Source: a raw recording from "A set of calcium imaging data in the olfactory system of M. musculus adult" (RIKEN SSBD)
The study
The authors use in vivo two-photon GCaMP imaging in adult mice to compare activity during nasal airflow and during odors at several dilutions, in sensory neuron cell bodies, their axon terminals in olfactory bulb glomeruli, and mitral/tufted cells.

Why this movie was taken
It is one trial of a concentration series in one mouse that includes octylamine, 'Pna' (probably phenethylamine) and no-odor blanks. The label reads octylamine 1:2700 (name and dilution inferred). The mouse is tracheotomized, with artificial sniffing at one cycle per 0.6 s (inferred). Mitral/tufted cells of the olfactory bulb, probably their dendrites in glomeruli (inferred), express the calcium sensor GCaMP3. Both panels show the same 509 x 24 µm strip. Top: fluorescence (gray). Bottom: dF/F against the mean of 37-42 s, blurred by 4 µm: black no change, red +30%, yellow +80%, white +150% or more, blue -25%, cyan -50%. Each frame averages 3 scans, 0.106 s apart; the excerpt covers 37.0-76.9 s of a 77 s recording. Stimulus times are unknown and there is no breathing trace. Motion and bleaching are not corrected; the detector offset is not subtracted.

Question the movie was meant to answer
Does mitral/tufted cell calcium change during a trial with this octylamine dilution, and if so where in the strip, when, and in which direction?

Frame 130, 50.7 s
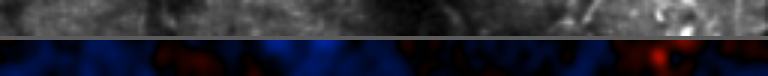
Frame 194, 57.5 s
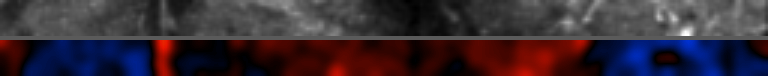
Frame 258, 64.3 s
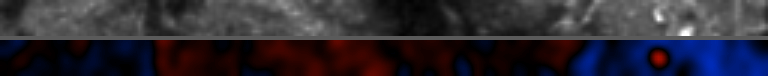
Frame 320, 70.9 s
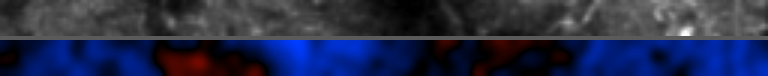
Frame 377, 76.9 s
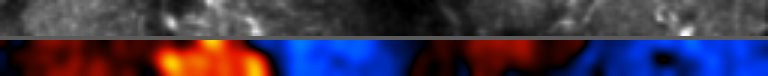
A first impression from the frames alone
One glomerulus-sized group of dendrites switches into a sustained plateau only after the sniff rhythm stops. Seen: the territory rises from about 71.1 s and reaches most of its height by 73 s. It holds about +35% on average (patches +50-70%) without rhythm to the end, beside neuropil that is 20-30% down. Its processes brighten in place. From the notes: the blank gains far less, 1:900 gains more, and both Pna trials also rise, so both odor history and airflow stop seem to matter. Inference: possible causes are odorant lingering in the still nose, release from airflow-driven inhibition, or a persistent depolarized state primed by odor. A strong response several seconds after the odor epoch, larger than the response during it, is not predicted by a simple feedforward account.

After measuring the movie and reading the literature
One glomerulus brightens after artificial sniffing stops
In five of five trials from one mouse, one glomerulus-sized patch of olfactory-bulb output dendrites brightened after the artificial sniffing stopped while neighbouring patches dimmed, weakly in the single no-odor trial and more in the four odor trials, but in one odor trial it was already bright before the stop.

Limits first: one mouse, one field, one trial per condition, a single blank recorded earliest in the numbering, no stimulus or flow record, and no way to test depth, inhibition or lingering odor.

In this tracheotomized mouse most dendrites in the strip flicker with each artificial sniff (1.65 Hz). At about 70.3 s the flicker stops. Gap-side neuropil falls to -42% and right-hand neuropil to -24%, as expected if airflow drove them. One territory about 62 µm wide does the opposite, climbing from +5% to +48% by 72-73 s and +62% at the end. The step of 55 points compares with at most 2.5 at 19 earlier times. The first reader's observation is real, with the amplitude underestimated and the 'plateau' untested because the excerpt ends 6.5 s later.

It looks like calcium rather than movement: the change map matches, at r = 0.93, the map in octylamine 1:900 while the pump still runs, and lateral shifts could produce at most 1.6 points. A depth shift is unlikely but not excluded; right-hand structure changes somewhat at the stop.

The other trials alter the interpretation. The territory rises after the stop in 5 of 5 trials: +20 in the blank, +35 and +110 after weak and strong Pna, +55 here, +49 after octylamine 1:900. So 4 of 4 odor trials exceed the one blank. Final level follows dilution in both odorants, but the octylamine step does not on this measure, because in 1:900 the territory had already reached +93% with sniffing on, having started near 62 s when the odor seems to end. 'Only after the sniff rhythm stops' is therefore false as a rule. The territory is not unique either: the mid region rises at the stop in 5 of 5 trials regardless of odor, and left neuropil dips then rises. The narrow band at its edge rises more in the blank than here.

Seen, then: a post-stop rise larger after odor. Untested: why. An odor after-effect combined with release from airflow-driven suppression is my best account (about 0.4), but the territory is not suppressed during odor, and the blank begins only about 2 s after the stop. Lingering odorant is nearly as likely (0.35). A self-sustaining state is weaker: two of four odor trials were declining by 74-77 s.

Nearest paper opened: PMC3027679, where air-sensitive rat mitral cells were mostly silent without airflow, the counterpart of the dimming neighbours. Prolonged post-odor glomerular signals are known. Left as new is a brightening after airflow stops; the probable source paper could not be read. Decisive tests: repeated blanks with varied stops, clean-air flush, receptor-terminal imaging, a structural channel.

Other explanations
1. Odorant lingering in the nose or mucus and driving receptors, with sniffing partly clearing it (about 0.35). For: final level follows dilution in 2 of 2 odorants, slow ramps, two amines that may be sticky (inference). Against: the blank rises too; the 1:900 rise with sniffing on shows 0.75 Hz bumps larger than its sniff-locked part (0.049 against 0.024).
2. Persistent depolarized state primed by odor, airflow stop only a trigger (about 0.1). For: no sniff rhythm. Against: rise in the blank; decline by 74-77 s in 2 of 4 odor trials.
3. Drift, state or trial order (about 0.1). The only blank is the earliest-numbered trial, so odor and order are confounded. Against: control windows before 55 s give at most 7.4 points; resting brightness before main (0.188) equals 1:900 (0.186) and blank (0.191), though Pna 1:2700 is dimmer overall (0.159).
4. Depth shift at pump stop (about 0.05). Against: same map with the pump running, lateral motion worth at most 2.5 points. For: right-region structure correlation drops to 0.79-0.91 at the stop with apparent shifts up to 0.75 px; depth itself cannot be tested.
5. An unrecorded second event at about 70 s shared by all trials: cannot be separated from 'sniff stop'.

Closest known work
NEAREST OPENED: PMC3027679 (passages read): rat, double cannulation, mitral units with deodorized nasal airflow ON versus OFF. Same: controlled nasal airflow with an OFF state; 12 of 45 cells were air-sensitive and 75% of those silent with airflow off, matching our dimming neighbours. Left as new: a dendritic territory that brightens after the stop (5 of 5 trials, one mouse) and brightens more after odor (4 of 4 odor trials against one blank).
PMC8059884 (passages read): glutamate and calcium signals on M/T dendrites, with prolonged increases after odor offset and slow facilitating rises; suppression mostly reflects reduced input. Same: slow, outlasting glomerular signals. Differs: no airflow stop; weighs against lateral inhibition.
PMC3578271 (passages read): juxtaglomerular OFF responses at odor offset. Differs: cell type, transient, no airflow stop.
PMC3610170 (passages read): apparent odor-offset responses explained by sniff bursts, awake mice.
PMC7378796 (passages read): sniff-locking and mechanosensation; no airflow stop in passages read.
PMC6826284 (passages read): odor sorption; no lingering-amine test in passages read.
PMC6768483 (term search): no match.
Matsumoto 2009 (persistent mitral discharge) and Patterson 2013 (odor afterimage; PMC3761593 not open): only titles seen; they suggest post-odor persistence is a known kind.

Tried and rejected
'Only after sniffing stops' was rejected by 1 of 4 odor trials (1:900). 'One territory only' was rejected by the mid and left regions (5 of 5). Strict dose order of the step is not supported for octylamine. The narrow band at 155-165 was tried as part of the territory and rejected: its stop step is larger in the blank (+68) than in main (+53), and it responds during odor, so it behaves differently; since trials are shifted by up to 11 px, some mixing at that edge is possible. Lateral motion: at most 2.5 points. Duplicates and clipping: none relevant. Carry-over of resting brightness from 1:900 to 1:2700: none seen. 'Lower dose falls into a preferred window': main shows no response during odor (inference). Trial 17 could not be opened. No second blank.
PROCESSING: averaging 3 scans (0.106 s) and light smoothing cannot create a multi-second, +55-point rise, and I used the gray panel rather than the dF/F colors. The unsubtracted detector offset and fixed display scaling make percentages approximate; absolute steps give main .105, blank .041, 1:900 .096, Pna 1:100 .215, Pna 1:2700 .054. The excerpt (37.0-76.9 s) hides the earlier history and cuts the rise off about 6.5 s after the stop, so duration and 'plateau' cannot be judged.

